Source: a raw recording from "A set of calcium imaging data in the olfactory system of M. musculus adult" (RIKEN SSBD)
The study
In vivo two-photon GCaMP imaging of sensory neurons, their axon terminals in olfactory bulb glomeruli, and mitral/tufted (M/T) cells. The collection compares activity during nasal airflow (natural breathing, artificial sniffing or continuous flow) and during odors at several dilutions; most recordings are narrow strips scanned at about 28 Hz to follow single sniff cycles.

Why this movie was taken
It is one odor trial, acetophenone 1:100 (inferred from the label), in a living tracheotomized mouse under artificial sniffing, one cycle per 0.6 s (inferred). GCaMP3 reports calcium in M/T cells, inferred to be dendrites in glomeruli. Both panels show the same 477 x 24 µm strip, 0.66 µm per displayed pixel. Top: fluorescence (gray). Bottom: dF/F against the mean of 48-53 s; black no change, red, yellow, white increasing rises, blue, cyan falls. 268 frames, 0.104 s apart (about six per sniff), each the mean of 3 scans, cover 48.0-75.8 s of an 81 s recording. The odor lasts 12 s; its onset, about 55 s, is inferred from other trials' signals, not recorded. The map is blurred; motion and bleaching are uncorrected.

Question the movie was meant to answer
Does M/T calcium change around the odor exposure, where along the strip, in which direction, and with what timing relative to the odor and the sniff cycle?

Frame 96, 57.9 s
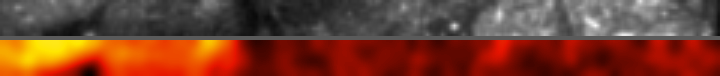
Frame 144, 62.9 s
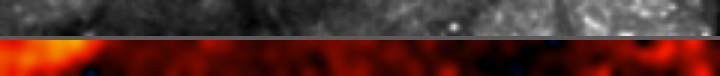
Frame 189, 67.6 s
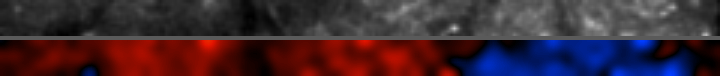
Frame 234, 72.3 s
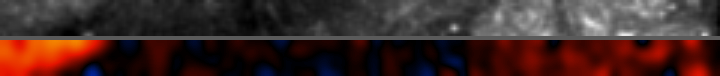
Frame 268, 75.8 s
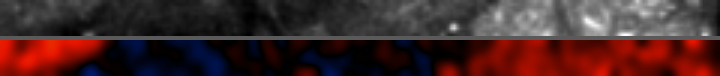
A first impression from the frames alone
The most strongly driven glomerulus pauses for about one sniff at the expected odor offset, then restarts. Seen: after 12 s of unbroken sniff-paced calcium, the far-end M/T dendrites miss one peak, fall almost to reference at 67.6 s, and begin refilling at 67.8 s inside the same border. The kymograph shows this as the only gap in an otherwise continuous rhythm. Both bright patches keep their airflow rhythm through it, so pump failure is unlikely. Simple odor washout predicts a steady decline, not near silence followed by recovery to nearly the earlier peak. Inference: a burst of interneuron inhibition at offset, a short block of sensory output after strong transduction, or a brief local flow or pressure change when the valve switches. The notes report the same pause in three repeat trials.

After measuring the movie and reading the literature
One silent sniff when the odor stops
In 4 of 4 repeat trials in one mouse, the most strongly odor-driven spot in its smell-processing brain area skips one sniff about when a 12-second odor should end, then resumes for at least eight seconds; whether the nose, the brain or the odor machine causes this is untested.

The tests that would settle the cause cannot be run here: no odor or flow trace, no blank valve trial, one odor duration, no sensory-terminal movie. What follows is a firm observation with an open cause.

In 4 of 4 trials of one field, the far-end glomerulus skips one sniff. Its calcium runs down almost to baseline, never below the baseline mean, and restarts on the next sniff. With a 0.40 s decay constant, drive in the missed sniff is 0.3-6.1 against 50-58 before; with 0.3 s up to a quarter of normal remains, so complete silence is model-dependent. The smallest earlier sniff is still more than three times larger. All sub-areas agree, and the image does not move.

Odor onset wanders by 0.73 s between trials, yet the last peak always follows it by 11.54 s. In sniff phase, the missing rise was due 20 cycles, 12.0 s, after the first. The likely meaning is that this is the first inhalation after the valve closes. The silence is then ordinary offset, and the surprise is the return: 68-80% of the earlier drive on the next sniff, declining over at least 8 s.

The restart is shifted. Far-end phase moves from 0.10 to about 0.18 cycle, close to the airflow phase of 0.20, at almost five times the airflow amplitude. Dilute leftover odor, or sensory neurons still primed and pushed by airflow, would fit.

Rechecking weakened the case for a glomerulus-specific event. In the missed sniff the middle zone and B2 lose drive in 4 of 4 trials and B1 in 3 of 4. Airflow rhythm continues, so full flow did not stop, but the loss of odor drive is shared. One clean inhalation followed by leftover odor is therefore my first choice (about 45%). A brief neural silence at step-down, by adaptation, spike inactivation, presynaptic or interneuron inhibition, comes second (about 30%). It gains from the much deeper far-end loss and from a rise in the second glomerulus, which exceeds earlier sniffs in 3 of 4 trials in one window but only 1 of 4 in another. An enlarged late middle-zone response to the last odor sniff, in 3 of 4, speaks against a plain gap and leaves room for a brief surge (about 15%).

The nearest paper opened shows presynaptic hyperpolarization after strong odor in flies despite sustained firing; OFF cells surround mouse glomeruli. I found no one-sniff M/T pause with restart, but Iwata et al. 2017, the probable source, was unreadable and may plot it. A photoionization trace with blank valve trials would decide first.

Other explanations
1. Neural silence at odor step-down (about 30%): adapted or inactivated sensory neurons, presynaptic inhibition, or an interneuron burst, then recovery on leftover odor or primed airflow response. For: loss is far deeper in the far-end glomerulus (about 90-99%) than in B2 (27-39%) or the middle zone (11-44% of its rise); L2 rises. Against: a glomerulus driven only by odor would lose most in a delivery gap anyway; other areas dip too; no fall below baseline; recovery in one 0.6 s sniff is fast for sensory adaptation.
2. Brief odor or pressure surge at the valve blocking the most sensitive neurons (about 15%). For: L2 and late middle-zone rises. Against: the bright patches, which rose strongly at onset, dip.
3. Flow stop or pump failure (<5%): the B1/B2 rhythm continues on time. A partial flow change is not excluded.
4. Motion, display, averaging or file artefact (<2%): checks. The gray panel, which is not referenced to baseline, shows it; three-scan averaging (0.104 s) cannot create a 1.25 s gap; the 24 um strip limits sampling to part of each glomerulus. A focus change limited to one glomerulus in four trials is very unlikely.
5. Fixed recording time (<2%): pause follows onset over a 0.73 s range. A fixed delay after onset cannot be separated from offset, since every trial lasts 12 s.

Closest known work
Nearest, PMC4994068 (opened): fly sensory neurons after strong odor show presynaptic hyperpolarization right after offset while peripheral firing is sustained. Same: brief silence at offset with persisting input. Differs: fly, presynaptic, no sniffing. Left as new: a one-sniff pause and restart in a mouse M/T glomerulus, 4 of 4 trials, cause untested.
PMC3578271 (opened): mouse juxtaglomerular neurons with OFF responses that follow odor duration; a possible inhibitor, but no one-sniff M/T pause in the passages read.
PMC8092659 (opened): describes prolonged current after odor blocking spikes in NCKX4-knockout sensory neurons; no bulb imaging.
PMC7198493 (opened): depolarization-induced silencing without OMP, during stimulation.
PMC8059884 (opened): M/T glutamate input can return slowly after offset; no pause and restart in passages read.
PMC6597857, PMC7378796 (opened): sniff-locked dynamics; no offset pause in passages read.
PMC3610170 (opened): offset responses through changed sniffing in awake mice; the sniff rhythm here stays regular.
PMC11908152, PMC5719977, PMC5890244 (opened): nothing on offset pauses in passages read.

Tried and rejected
Motion, duplicate frames, saturation; single-spot origin (five sub-areas agree); fixed recording time; full flow stop. Dropped after rechecking: that the middle zone peaks nearly normally in the missed sniff, that L2 shows its largest response in every trial, and that B1 is untouched. Lateral disinhibition is not shown: L2 and middle-zone rises start at +0.4 to +0.6 cycle, at or slightly before the missing far-end rise, too close to order at 0.104 s. Ten searches found neither the source text nor an M/T offset pause.

